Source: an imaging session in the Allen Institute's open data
# Inhibitory neurons in visual cortex register a picture that the learning mouse ignores

A mouse that was learning to lick whenever one photograph replaced another had a blind spot. It reported changes to seven of its eight pictures 29 to 55% of the time, but changes to the eighth only once in 33 tries. The inhibitory neurons of its primary visual cortex responded to the neglected picture, distinguished it from the others and responded more strongly when it first appeared. In the shallowest cells, however, that boost was unusually weak.

The interneurons followed the screen and the animal's locomotion closely, and its individual decisions very little. How they did so depended on depth. Cells in layer 2/3 tended to like the same pictures. Cells nearest the surface were more individual, and some superficial cells surged when the pictures stopped altogether.

## The circuit and the experiment

Cortical inhibition comes from several families of neurons. In the established picture, parvalbumin (PV) cells inhibit the cell bodies of excitatory neurons, somatostatin (SST) cells inhibit their dendrites, and VIP cells mainly inhibit other interneurons. Layer 1 has its own interneurons, which sit among long-range inputs from other areas. In this mouse the calcium indicator jGCaMP8s was targeted to all inhibitory families at once, so any assignment of a cell to a family below is a guess.

The recording covers 486 interneurons in a column 400 µm wide. They lay at eight depths from 34 to 311 µm, roughly from layer 1 to the border of layer 4, and each was sampled about 11 times a second for an hour. Activity is given as a percentage change in fluorescence: relative to a slowly updated baseline (ΔF/F) for responses to pictures, and to a fixed reference for slower effects.

The mouse, a four-month-old male, was head-fixed on a running disc and was in the first stage of training that uses natural images. A picture flashed for 250 ms every 750 ms, with grey in between. After a variable number of repeats it changed, and a prompt lick earned water. The pictures are named here by their catalogue numbers. The mouse caught 100 of 263 scored changes, with 58% success in the first half hour and 20% in the second. It started licking on about 6% of unchanged flashes and ran for about three quarters of the session.

The basic visual response was nearly universal. Flashes excited 443 cells (91%) and lowered the signal of 22; 79% were still excited after a harsher subtraction of the glow from surrounding fibres. The population response reached half its peak about 80 ms after the picture appeared, and 256 cells responded to all eight pictures.

## 1. The mouse ranks the pictures, but the interneurons register all eight

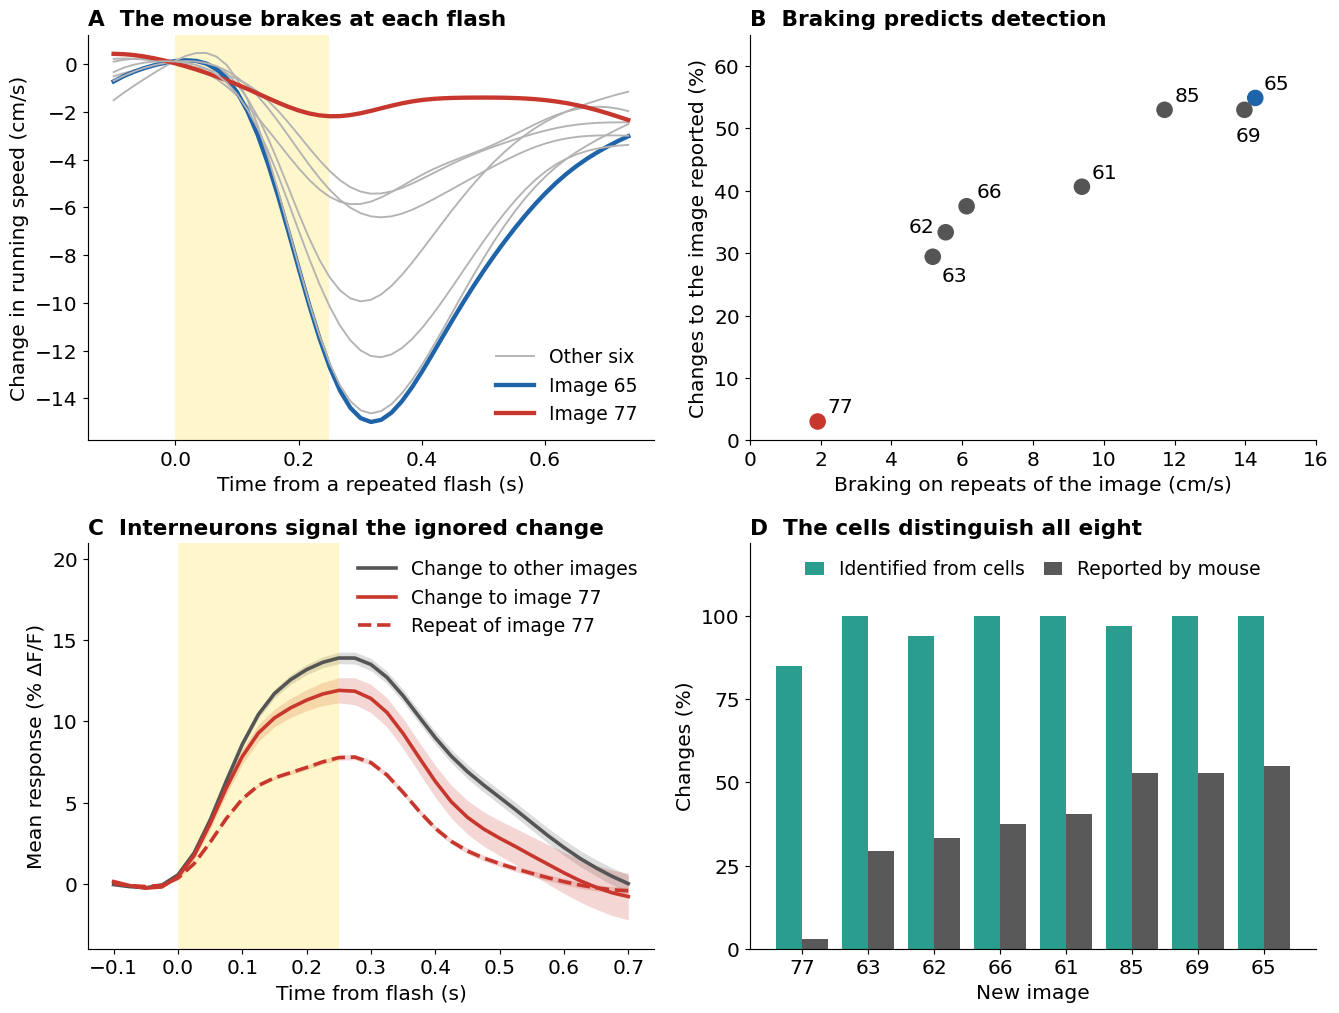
The mouse's running revealed how it treated each picture. Even on repeated flashes that drew no lick, it braked briefly, reaching its slowest about 0.3 s after the flash began (panel A; yellow marks the flash). From a speed of about 37 cm/s, it lost 14 cm/s for image 65 but only 2 cm/s for image 77. Braking faded in the second half hour, along with success.

Braking on these uneventful repeats predicted how often the mouse reported a change to the same picture (panel B). The correlation across the eight pictures was 0.93, and 0.97 without image 77. Image 77 was the neglected one, and its single hit was far fewer than chance would give (p < 0.001 against outcomes shuffled within ten-minute periods). Direction mattered. In the first half hour the mouse caught 13 of 15 changes away from image 77, but only 1 of 15 changes to it. The mouse did slow on the first flash of image 77, but not reliably more than on the flash before.

The population gave image 77 a fairly ordinary response (panel C). It rose by 6.8% on its repeats, against 6.7% for all pictures, and by 10.4% when it arrived as a change. The pattern of responses to a single flash identified the new picture on 97% of held-out changes, where chance is one in eight. This included 28 of the 33 changes to image 77, the lowest score of the eight (panel D). Across pictures, the size of the whole population's response to a change did not track the mouse's success (r = 0.14).

The 113 cells at 34 and 72 µm were the exception. Their boost, the extra response to a change over a repeat, was 2.3% ΔF/F for image 77 and 4.7 to 9.1% for the others. It followed the mouse's success across pictures (r = 0.84, against 0.20 in deeper cells), and did so equally on missed changes, so licking does not explain it. With only eight pictures and several depths compared, this remains tentative.

The cortex thus had the information, and the failure probably lies in how much weight it was given. My guess is that the mouse had not yet learned a general rule of "anything different". Each picture may evoke an urge to stop, which a change amplifies into a lick for some pictures only, although stray licks on repeats did not follow the ranking. The shallow cells could receive that weighting through long-range inputs. The feature behind the ranking is unknown, and may lie outside this patch of cortex's view.

## 2. The change signal is brief and appears whether or not the mouse acts

The first flash of a new picture drove the population 1.8 times as strongly as later repeats, 11.9% against 6.7%. The boost was reliable in 344 cells (71%), and only 10 showed the reverse. It was about twofold in the three shallowest planes and 1.5- to 1.8-fold below them. On missed changes, where no drinking followed, the response fell from 11.5% to 7.1% by the very next flash.

Movement did not create this signal. On 37 changes that arrived while the mouse stood still, the cells rose by 11.4%, against 4.5% for repeats at rest. Within the first quarter second, well before the typical lick at 0.57 s, the population ranked a change above a repeat in 95% of held-out comparisons. For image 77 the figure was 96%.

This early activity said little about what the mouse would do next. The change pattern was somewhat clearer before hits than before misses, but most of that difference went with the picture shown, the time in the session and whether the mouse was running. What remained was not reliable (r = 0.10, p = 0.12).

The likely mechanism is adaptation. A repeated picture weakens the excitatory pathways it uses, a new picture recruits fresher ones, and interneurons inherit the larger input. This would produce a change signal without any learned rule.

## 3. Locomotion switches most of the population on, and stopping explains most of the dip after reward

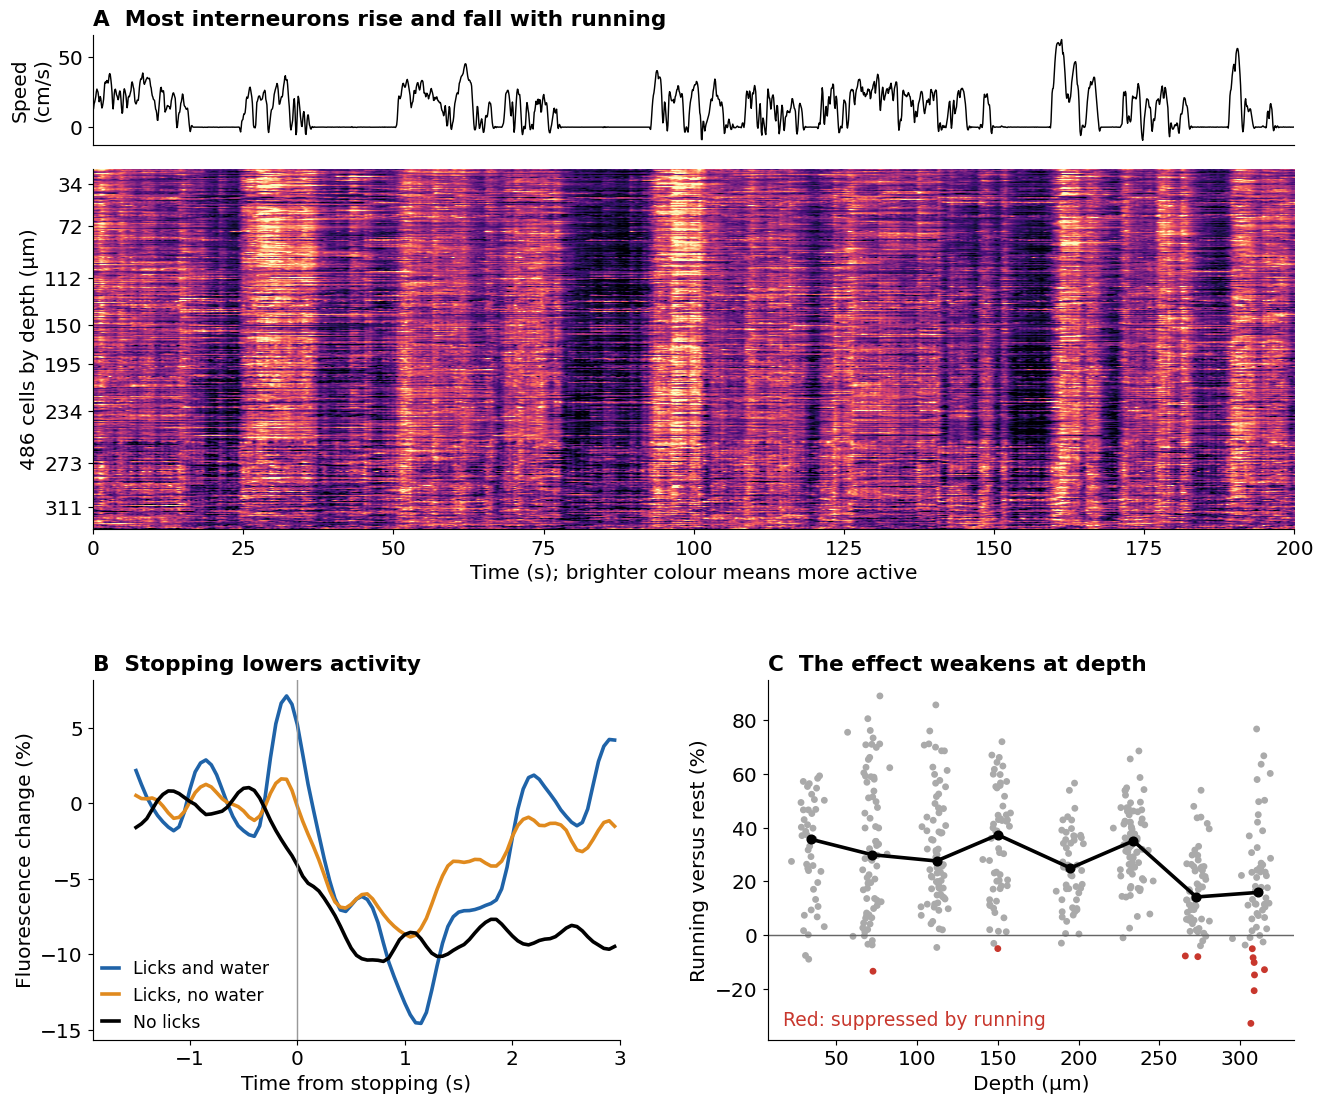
Running raised the activity of 384 cells (79%; panel A). In the second half hour, when nearly all resting occurred, the median cell was 26% brighter during running with the same picture on the screen. The effect was closer to a switch than a speedometer. About 70% of the full rise was already present at 1 to 5 cm/s. When the mouse set off from rest, the population began rising a few tenths of a second before the disc moved. Locomotion and picture identity were of similar importance, explaining 16% and 14% of the median cell's flash-to-flash variation in held-out data.

After a successful lick, 330 cells dipped, which could be mistaken for a reward signal. But the mouse stopped in order to drink, and stops of every kind lowered activity (panel B). About a second after stopping, the population had fallen by 12% in 89 rewarded stops, by 8% in 30 stops with fruitless licking and by 10% in 37 stops without licking. On the five hits that began from rest, activity went up instead. Rewarded stops did give the deepest dip, so a small effect of drinking remains possible.

The running effect weakened abruptly at depth (panel C). Its median was 32% down to 234 µm and 14% at 273 and 311 µm. The drop also appeared among cells of similar brightness and in uncorrected fluorescence. Eleven cells appeared suppressed by running, nine of them in the two deepest planes. Most of these were merely flat before the glow of surrounding fibres was subtracted, so they are safer described as cells that escape the general rise.

Other work shows that locomotion recruits VIP, SST and PV cells alike during visual stimulation (Pakan and colleagues, eLife, 2016), which fits the breadth seen here. The early, switch-like rise suggests a shared arousal or motor-related input, although arousal was not measured separately. The depth trend is less expected. On a grey screen, Dipoppa and colleagues (Neuron, 2018) found PV cells below 300 µm more positively related to running than those above. The different stimulus and the mixture of families here may explain the contrast.

## 4. Cells in layer 2/3 agree more about the pictures than the shallowest and deepest cells

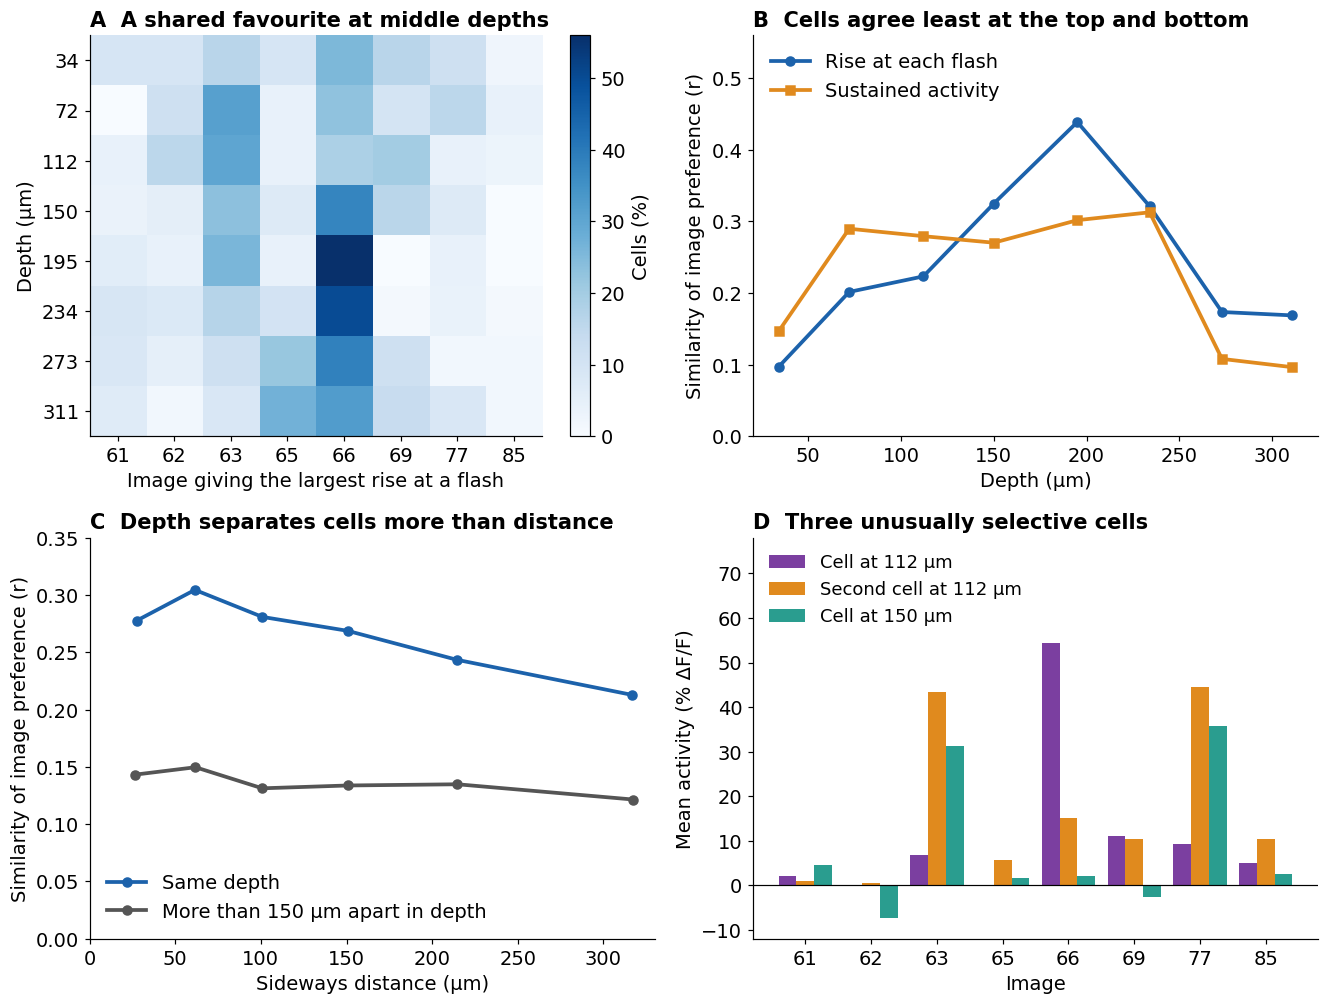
Although most cells answered most pictures, their preferences were dependable. The median cell's profile across the eight pictures correlated at 0.91 between separate sets of trials. Forty cells from any one depth were enough to identify the picture on 77 to 85% of flashes.

What varied with depth was how much the cells agreed. At 150 to 234 µm, 88 of 184 cells (48%) rose most at flashes of image 66, compared with 22% of shallower cells (panel A). With running accounted for, these flash profiles correlated between two cells on average at 0.10 at 34 µm, 0.44 at 195 µm and 0.17 at 311 µm (panel B). Sustained activity over flash and gap showed a plateau instead of a peak: about 0.3 from 72 to 234 µm, and 0.10 to 0.15 above and below. By that measure the middle cells were split between images 62 (37%) and 66 (33%).

The deepest plane also had different tastes. Image 65 drew the largest rise from 27% of its cells, against 8% in the middle planes, and its average profile barely resembled that at 195 µm (r = 0.15).

Sideways distance mattered less (panel C). Within a plane, similarity fell from 0.30 for cells less than 80 µm apart to 0.21 for those more than 250 µm apart. Cells lying nearly one above the other, but about 150 to 250 µm apart in depth, reached only 0.15.

Stray light from surrounding fibres makes cells look alike, and it sharpens the peak at 195 µm, where the least was subtracted. A harsher, uniform subtraction halved that peak but kept a broad hump: 0.04 at the surface, 0.15 to 0.22 from 72 to 234 µm and below 0.10 in the two deepest planes.

A plausible explanation is that layer 2/3 is rich in cells that pool many nearby excitatory neurons, and so converge on whatever drives this patch of cortex best. PV cells are known to be broadly tuned and densely connected, though individually distinct (Znamenskiy and colleagues, Neuron, 2024). Layer 1 cells may sample more varied long-range inputs, and the deepest cells may receive more from the thalamus or layer 4.

A few cells were strikingly selective (panel D). One at 112 µm averaged 54% ΔF/F during image 66 and no more than about 11% during any other picture. Two others, 195 µm apart sideways, both singled out image 63 and the neglected image 77. Picture identity explained 63 to 76% of the variation in these three cells. Presumably a narrow set of inputs dominates each.

## 5. One cell in eight climbs during the grey gap

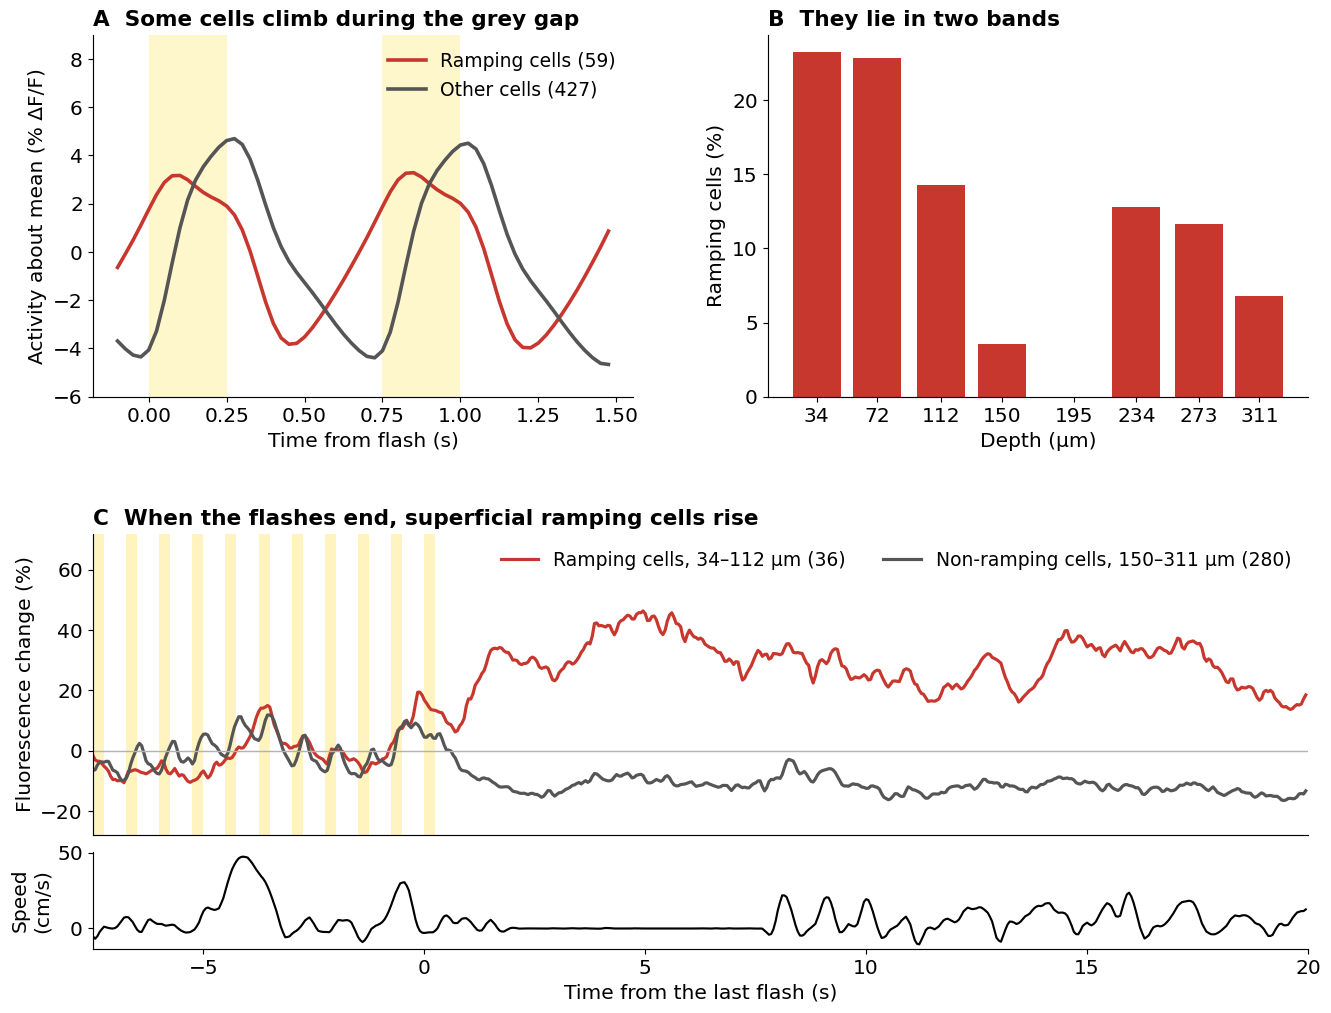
Most interneurons peaked just after a flash ended and then decayed until the next. Distinct responses to the picture's disappearance were rare, clear in only about 3% of cells. But 59 cells (12%, by a strict count) followed another rhythm (panel A). They reached a low point about 0.2 s after the picture vanished and climbed through the rest of the gap. In the last 0.2 s or so of grey they gained about 3% while other cells lost about 3%.

These ramping cells lay in two bands (panel B). They made up 36 of 183 cells at 34 to 112 µm and 21 of 197 at 234 to 311 µm, but only 2 of 106 in between. The superficial ones turned downward about 0.1 s into the next flash, whereas the deeper ones stayed high until it ended. The ramp was not just the mouse speeding up after braking, since 55 of the 59 still climbed when it stood still. Nor did it come from surrounding fibres, whose signal mostly fell at that moment. Over the hour, the ramp during running roughly tripled in the deeper band, but grew by only about 60% in the superficial one, where it was clear from the first quarter hour.

In this task, VIP cells are known to be driven by novel pictures, but to ramp between familiar ones and be suppressed by their onset (Garrett and colleagues, eLife, 2020). The superficial rampers may be VIP or layer 1 cells already in such a mode early in training, while most of the population remains picture-driven.

## 6. When the pictures end, many superficial cells rise, especially the ramping ones

After the final flash the recording ran for another 20 s without pictures, and the population split (panel C of the last figure). Between 2 and 7.5 s afterwards, the 36 superficial ramping cells were on average 35% brighter than during the last flashes, with a median of 21%. Non-ramping cells from 150 µm downward fell by 11%. The mouse was standing still, which normally lowers activity. No other pause in running separated the two groups even half as far, and they remained apart until the recording ended.

About half of the superficial ramping cells gained more than a fifth, but so did a quarter of their 147 non-ramping neighbours, whose median barely moved. Six cells more than doubled in brightness, all at 34 µm. The deeper ramping cells did not join in, falling by 6%, so the two bands may contain different kinds of cell.

A ramp can look like a prediction of the next flash, but a simpler mechanism would do. Each picture may recruit inhibition, perhaps from SST cells, that holds these neurons down. They recover in the gap, and keep recovering if no picture comes. Their long-lasting rise favours this over a precisely timed expectation. So does the grey period before the task, when they were already about as active as during running in the first minutes of flashes, while their non-ramping neighbours were about 10% dimmer. The ending happened only once, however, and surprise could have contributed.

## 7. Shallow and deep cells drift apart in brightness over the hour

Between the first and last quarter hours, at matched running speed and pictures, the median cell at 195 to 311 µm brightened by 20%. The median cell at 34 to 112 µm dimmed by 7%. Among the 247 deeper cells, 122 gained more than a fifth and only 5 lost as much. Among the 183 superficial cells, 13 gained and 42 lost that much.

It is tempting to read this as inhibition shifting deeper as the pictures became familiar or the mouse lost interest. The evidence is mixed. The focal plane moved by no more than 1.5 µm, and cells within one plane drifted by very different amounts. The deeper cells were also 11% brighter on the blank screen after the task than before it, despite far less running, whereas superficial cells changed little. The drift could be a slow change in tonic firing with satiety or arousal. It could also be optical, since the four shallow and four deep planes were probably scanned by different laser beams, and the drift changes sign near that boundary.

The visual response itself held up. The median flash response went from 4.1% to 3.9% in superficial cells and from 6.3% to 7.2% in deeper ones, while the mouse's success fell from 60% to 10%.

## What this suggests about the circuit

In this one mouse, partway through learning, inhibitory activity in primary visual cortex rose with visual input, with a change of picture and with locomotion. Superficial, middle and deep interneurons combined those influences differently, and a superficial minority surged when the pictures ceased. The local circuit carried enough information to report nearly every change, including those the mouse all but ignored. What this animal still had to learn was probably how to use that information.

